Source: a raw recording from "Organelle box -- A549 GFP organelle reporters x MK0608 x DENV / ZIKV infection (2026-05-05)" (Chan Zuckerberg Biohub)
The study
Live human A549 lung adenocarcinoma cells carry one GFP organelle marker and one mCherry virus reporter. They are filmed with or without dengue or Zika virus, and with MK-0608, an inhibitor of viral genome replication, or its solvent DMSO.

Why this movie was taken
It is one of 16 fields of the uninfected, drug-treated well (30 µM MK-0608), a control beside uninfected DMSO (E2) and Zika-infected DMSO (E4) wells. Fields of a well may overlap and are not independent replicates. Top left: GFP-SEC61B, marking endoplasmic reticulum, as a maximum projection that may not span the cells' depth. Top right: label-free phase, one plane. Bottom left: mCherry pAL17, a Zika translocation sensor; from general knowledge, such sensors sit in the endoplasmic reticulum and move into the nucleus when the viral protease cuts them. Bottom right: merge, GFP green, mCherry magenta. There are only four frames, at 0, 6, 12 and 18 h after the first, so cells can move, divide or detach unseen. Scale 0.353 µm per pixel. Fluorescence is shown with gamma 0.7 and can saturate; bleaching, drift and focus are uncorrected.

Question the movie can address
Without virus but with the drug, how do the cells, their endoplasmic reticulum and the sensor's location look over 18 h, and does anything change?

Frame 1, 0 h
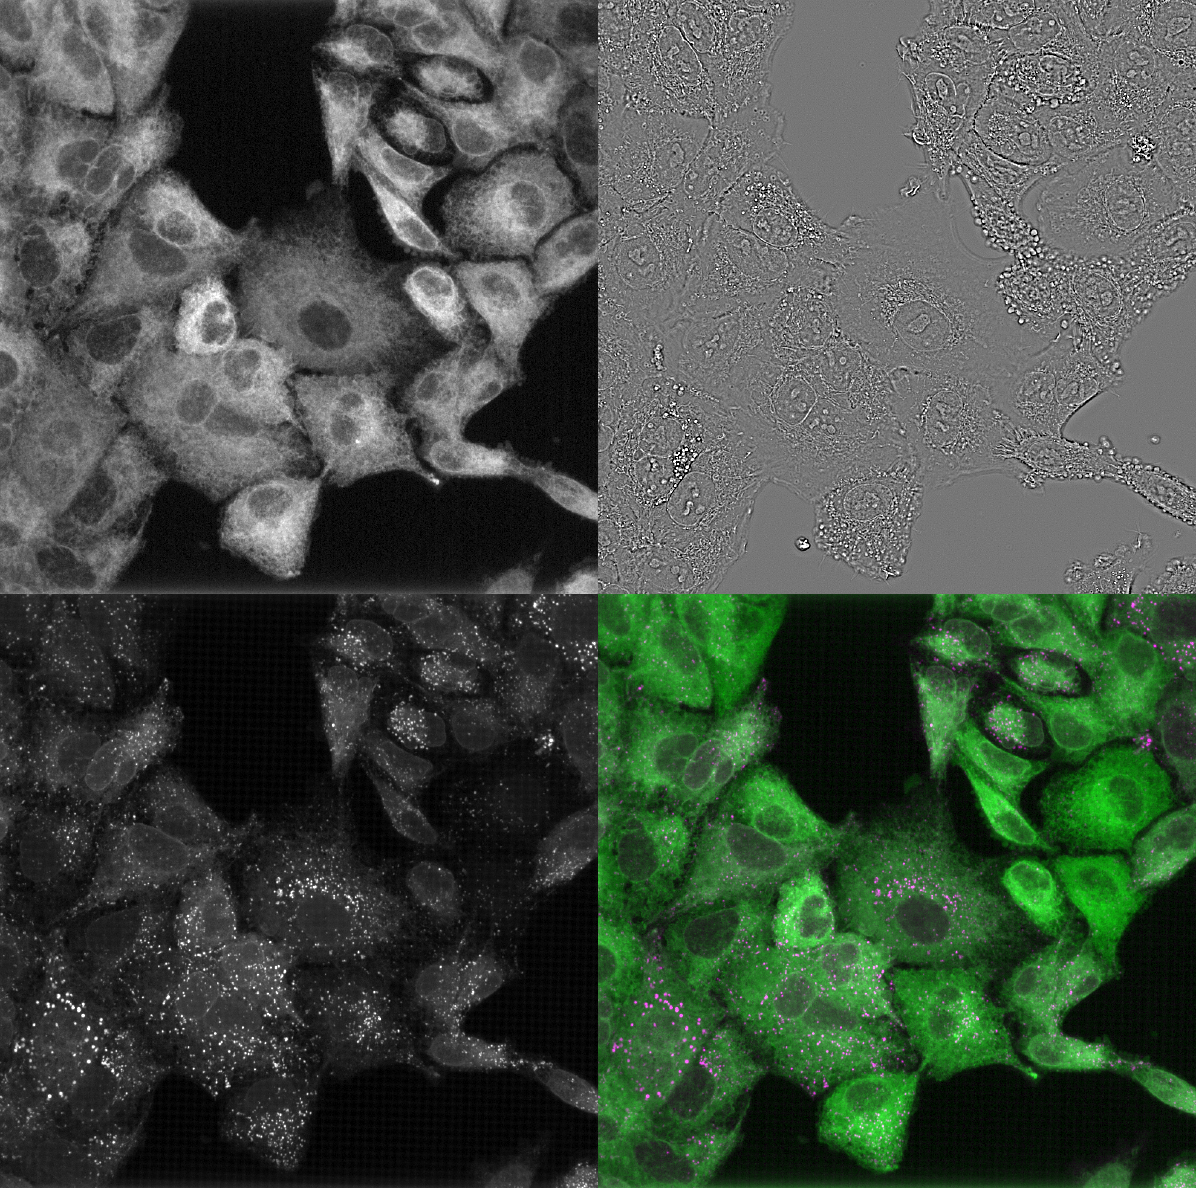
These A549 cells, derived from lung adenocarcinoma, grow as a patchy epithelial sheet, and each relies on an endoplasmic reticulum (ER) continuous with its nuclear envelope. SEC61B, part of the channel that passes new proteins into or through the ER membrane, outlines that network. Flaviviruses remodel this membrane to replicate, and their protease should cut the sensor and send mCherry into the nucleus. MK-0608, a nucleoside analogue, blocks viral RNA synthesis (PMC4862633). With no virus here, the well asks whether the drug alone disturbs the cells or sensor.

The cells look attached and mostly well spread, with roughly a quarter of the field still bare. Their ER forms a fine mesh, dense around the nucleus and thinner toward the margins, with nuclear envelopes showing as rims around darker nuclei. SEC61B brightness differs between neighbours, probably through expression level and cell thickness: a broad, flat central cell is dim, while compact cells are bright. At least two cells already hold two closely apposed nuclei, one at lower left and one just below the brightest compact cell, so some cells probably failed an earlier cytokinesis.

The sensor shows a faint cytoplasmic haze, some nuclear rims and many puncta, often beside the nucleus. Most nuclei match their cytoplasm. A few, mainly in compact cells near the gaps, look somewhat brighter than the thin cytoplasm around them, but they stay dim and rim-edged, so this is not good evidence of cleavage. The puncta may be lysosomes holding acid-resistant mCherry, or sensor aggregates. Phase shows abundant granules and vesicles, especially in cells bordering the gaps; their identity and any link to the drug cannot be judged from one frame.

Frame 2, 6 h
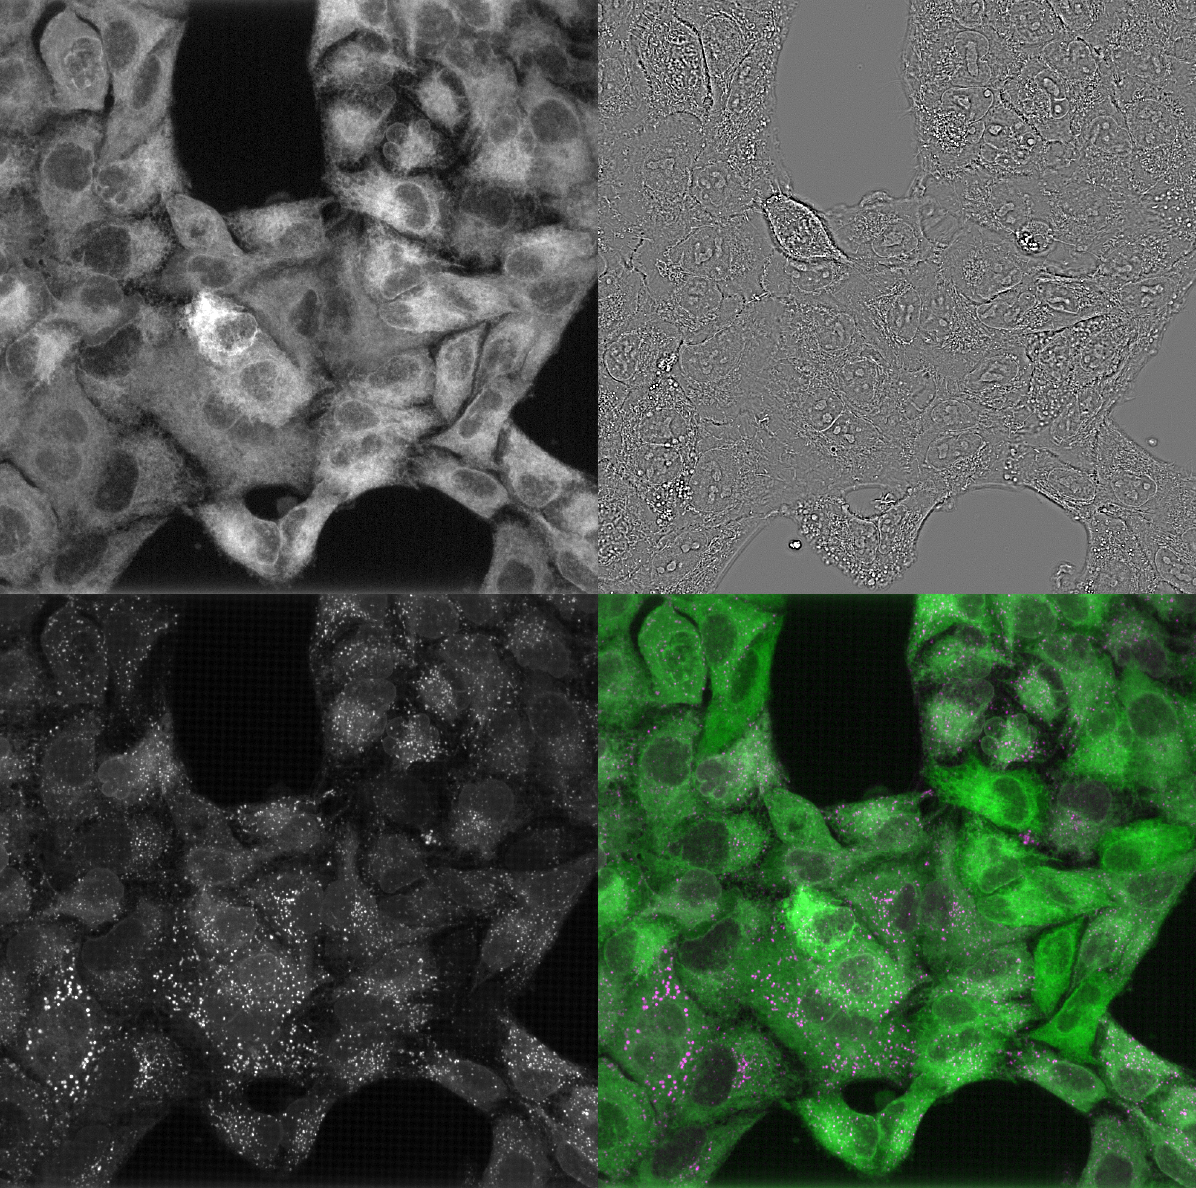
The sheet is becoming more continuous, as expected of migrating, proliferating A549 cells, so MK-0608 has not visibly stopped these cells from moving or spreading. Cells now bridge the lower part of the upper gap and occupy much of the open space at the right and lower right; the area without SEC61B has fallen from roughly 28% to 19% of the field.

Two cells beside the upper gap look as if they are in or near division. One, at upper left, is thick in phase and has no smooth nuclear rim: bright, folded ER surrounds a granular centre from which the sensor is partly excluded. The other, on the gap's lower bank, is tall and spindle-shaped with a small dark centre. Entry into mitosis is likely for the first and possible for the second. Other cells may have divided unseen: two smaller, paired nuclei lie where the broad, dim cell had one large nucleus, and the lower-edge cell is replaced by a two-nucleus pair. Migration or overlap could also explain both.

Many refractile beads that studded the right-hand cells are gone or fewer, perhaps because stressed or blebbing cells flattened; this argues against steadily worsening toxicity there. The ER keeps its mesh and nuclear rims elsewhere, although one compact cell is brighter, perhaps through thickening or higher SEC61B expression. A cell at upper right shows several small, rim-bounded nuclear lobes.

The sensor remains in haze and puncta, including a persistent perinuclear cluster around the paired nuclei at lower left, with no clear nuclear filling. The binucleate cell below the brightest compact cell contains a single small, dark droplet.

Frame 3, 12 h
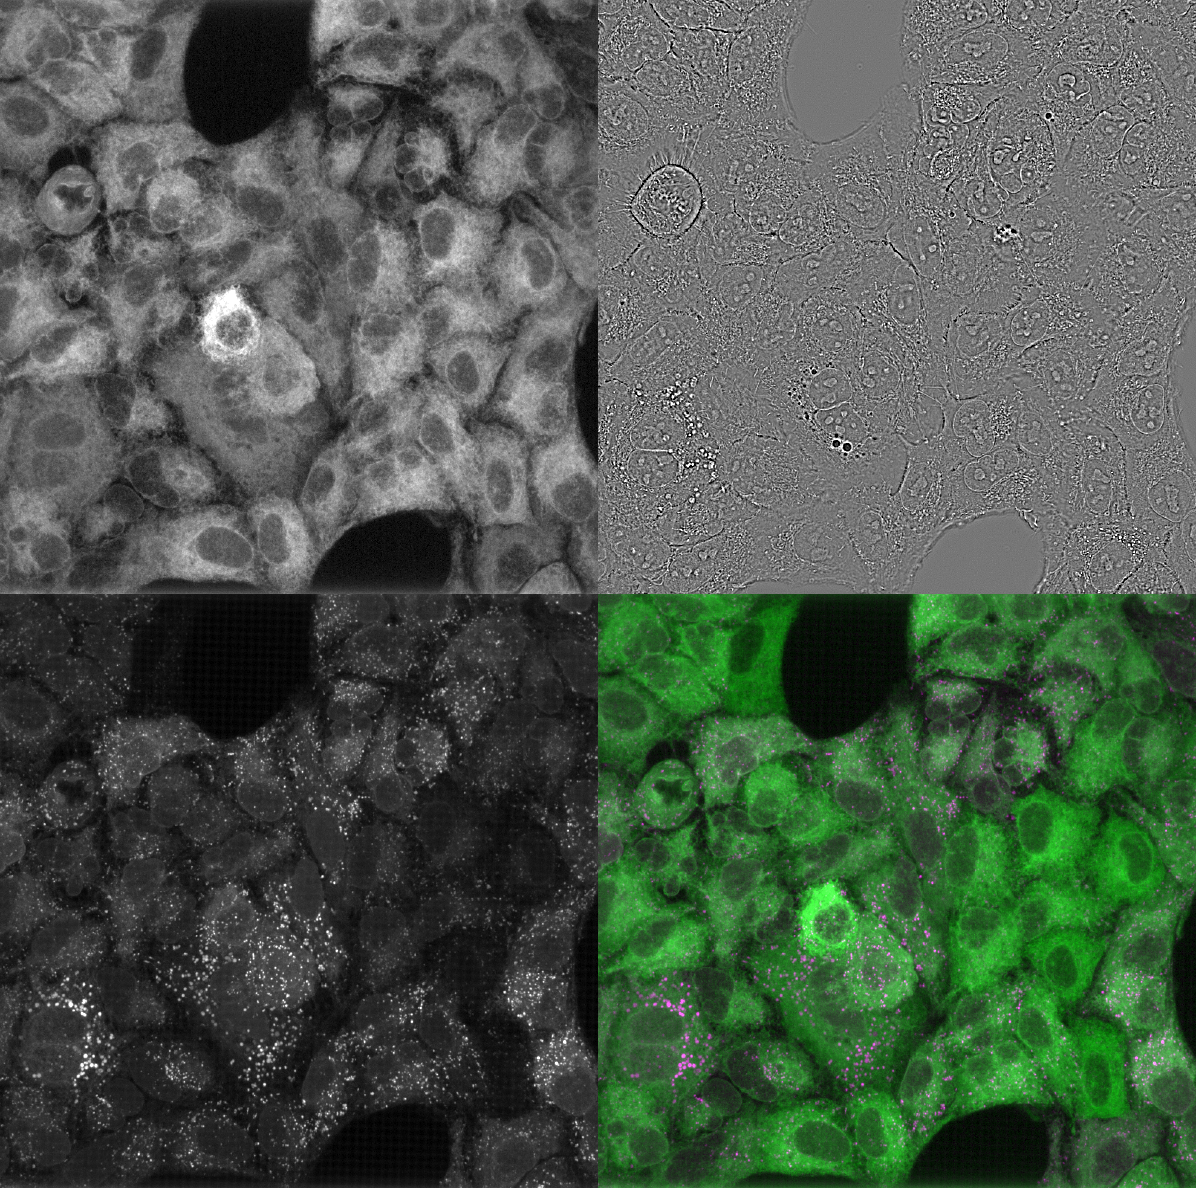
The sheet keeps closing over its gaps, and at least one cell is caught in mitosis, so 30 µM MK-0608 has not prevented entry into division. At the left, a cell has rounded up to about 23 µm while staying tethered by spiky retraction fibres. SEC61B and the sensor are both excluded from an irregular central mass, most likely condensed chromosomes, and the ER fills the cytoplasm around it, with a few bright folds pressed against its edge. One frame cannot show whether this cell will finish dividing. The two thick cells beside the upper gap are no longer recognisable; flat cells, including closely paired nuclei, occupy their areas, so they probably divided or respread.

Cells have pushed the upper gap's lower edge inward, nearly filled the right-hand gap and closed the small lower hole, through migration and spreading, probably with proliferation; bare area is now roughly 9% of the field. Interphase cells keep ER mesh and nuclear rims, and the brightest compact cell persists, rounder. A cell at upper right still has a cluster of rounded nuclear lobes: SEC61B rims bound them, and phase shows nucleolus-like bodies in several, which favours nuclear lobes over vacuoles. A drug cause cannot be assigned.

The broad cell below the brightest compact cell, which has had two nuclei since the start, now holds several dark, round droplets beside them where one small droplet was visible at 6 h. They may be lipid or vacuoles.

The sensor stays in puncta and haze, again without clear nuclear filling.

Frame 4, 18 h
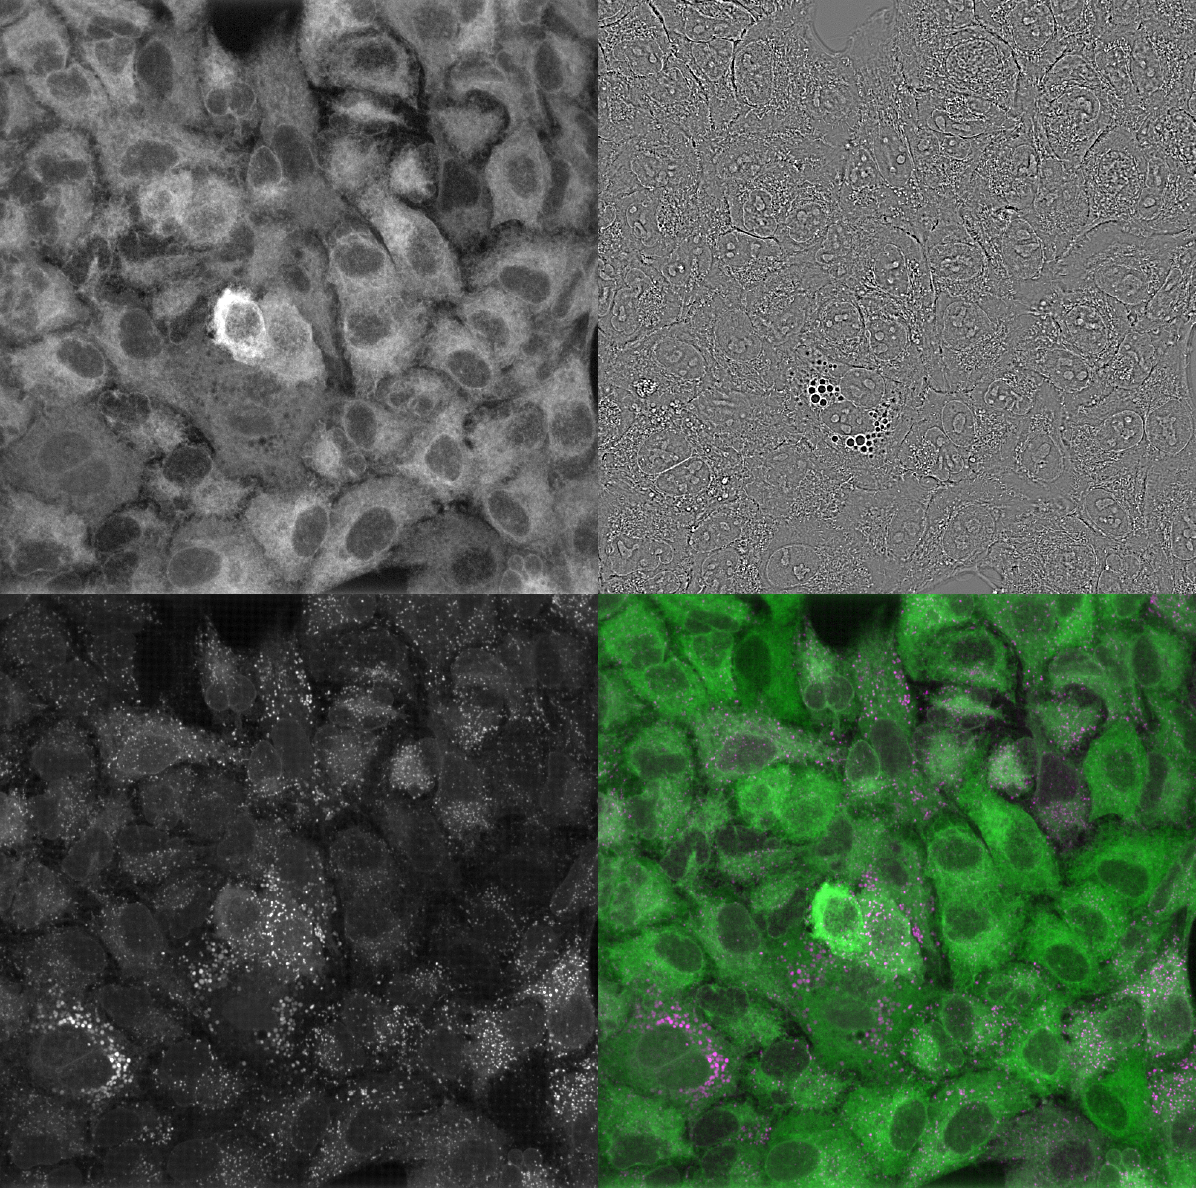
The sheet is approaching confluence: cells have filled most of the upper gap and nearly closed the lower and right-hand ones, leaving only about 2% of the field bare, so migration and spreading continue at 18 h under MK-0608. The mitotic cell is no longer rounded and flat cells occupy its area. It probably finished dividing and respread, but its daughters cannot be identified with certainty.

The binucleate cell below the brightest compact cell has accumulated many more, and larger, dark droplets around its nuclei: more than twenty, the largest about 3 µm across. SEC61B is dimmer at the droplets than just around them, which suggests that they displace the ER, as lipid droplets or vacuoles would. The cell's sensor spots have gathered into the same crescents and look rounder, while the largest droplet leaves a hole in the sensor signal too. Because this build-up is prominent in one cell, it is not a uniform response; individual variation or stress could explain it, and nothing here reports whether the drug contributes.

Elsewhere the ER keeps its mesh and nuclear rims. The sensor remains in haze and puncta, including an arc beside the paired nuclei at lower left. One nucleus at upper right looks sensor-tinted in the merge, but its SEC61B is low and its mCherry is no higher than in its own cytoplasm, so cleavage is not indicated. Judging subtler drug effects needs the DMSO well.

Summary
These A549 cells carry their ER as a mesh continuous with the nuclear envelope, which SEC61B outlines. The mCherry sensor should enter the nucleus only after viral protease cuts it, and no virus was added. At 0 h the cells form a patchy sheet around open gaps, with many refractile beads on cells at the right and at least two binucleate cells. By 6 h they have advanced into the gaps, the right-hand cells have fewer beads, and two thick cells beside the upper gap look in or near division. At 12 h one cell has clearly rounded into mitosis, with ER and sensor excluded from a central mass, probably condensed chromosomes. By 18 h that cell is no longer rounded and the sheet is nearly confluent: the area without SEC61B falls from roughly 28% to 19%, 9% and 2%, probably through migration, spreading and some division. Interphase cells keep their ER mesh and nuclear rims throughout, while the sensor stays in haze, rims and puncta. The main local change is droplet accumulation in one broad, binucleate cell: one droplet at 6 h, several at 12 h and more than twenty at 18 h.

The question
The movie answers this partly. All four frames show attached cells with an organised ER and no strong nuclear filling by the sensor. Ten nuclei sampled at 18 h held about 0.6 to 1.2 times the sensor signal around them, and the few nuclei that stood out at 0 h were dim cells with thin cytoplasm. In one Zika-infected DMSO field, five filled nuclei sampled at 18 h reached about three to eight times their surroundings, so the sensor can respond and this field gives no sign of strong false activation. Gap closure and the mitotic cell show that the drug did not abolish spreading or entry into division. Uninfected DMSO fields also contain bead-covered cells, lobed nuclei and rounded, apparently dividing cells, so none of these is specific to the drug. The two drug fields measured closed their gaps at least as much as two DMSO fields, but starting densities differ, so a modest slowing or a failed division cannot be excluded. ER brightness per cell was not followed.

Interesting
First, one broad, binucleate cell below the brightest compact cell gains large droplets that seem to displace its ER and gather its sensor spots around them. Lipid storage or vacuolation could explain this; I am confident of the build-up, not its identity. Another drug field also has a multinucleate cell ringed by droplets at 18 h, while DMSO fields show small dark droplets, so the comparison is only a hint. The related nucleotide 2'-C-methyl-ATP can terminate RNA chains made by mitochondrial RNA polymerase in vitro (PMC3499576), so a mitochondrial contribution is worth testing. Neutral-lipid, lysosome and mitochondrial dyes, counted across both uninfected wells, would do so.

Second, two closely apposed nuclei at lower left seem to share one cytoplasm in all four frames, as do those of the droplet cell, and other cells show lobed nuclei. Failed cytokinesis or chromosome missegregation is possible, but both pairs are present at 0 h, so these frames do not show their origin, and lobed nuclei also occur in DMSO. DNA and membrane labels with frequent imaging would help.

Third, much of the sensor sits in puncta rather than following the ER mesh, and those around the lower-left pair draw into a tight arc by 18 h. Lysosomal mCherry is plausible, since red fluorescent proteins can be cleaved from their fusions and accumulate in lysosomes (shown in C. elegans, PMC10085801); aggregates are equally so. LAMP1 co-labelling and lysosome inhibition could distinguish them.

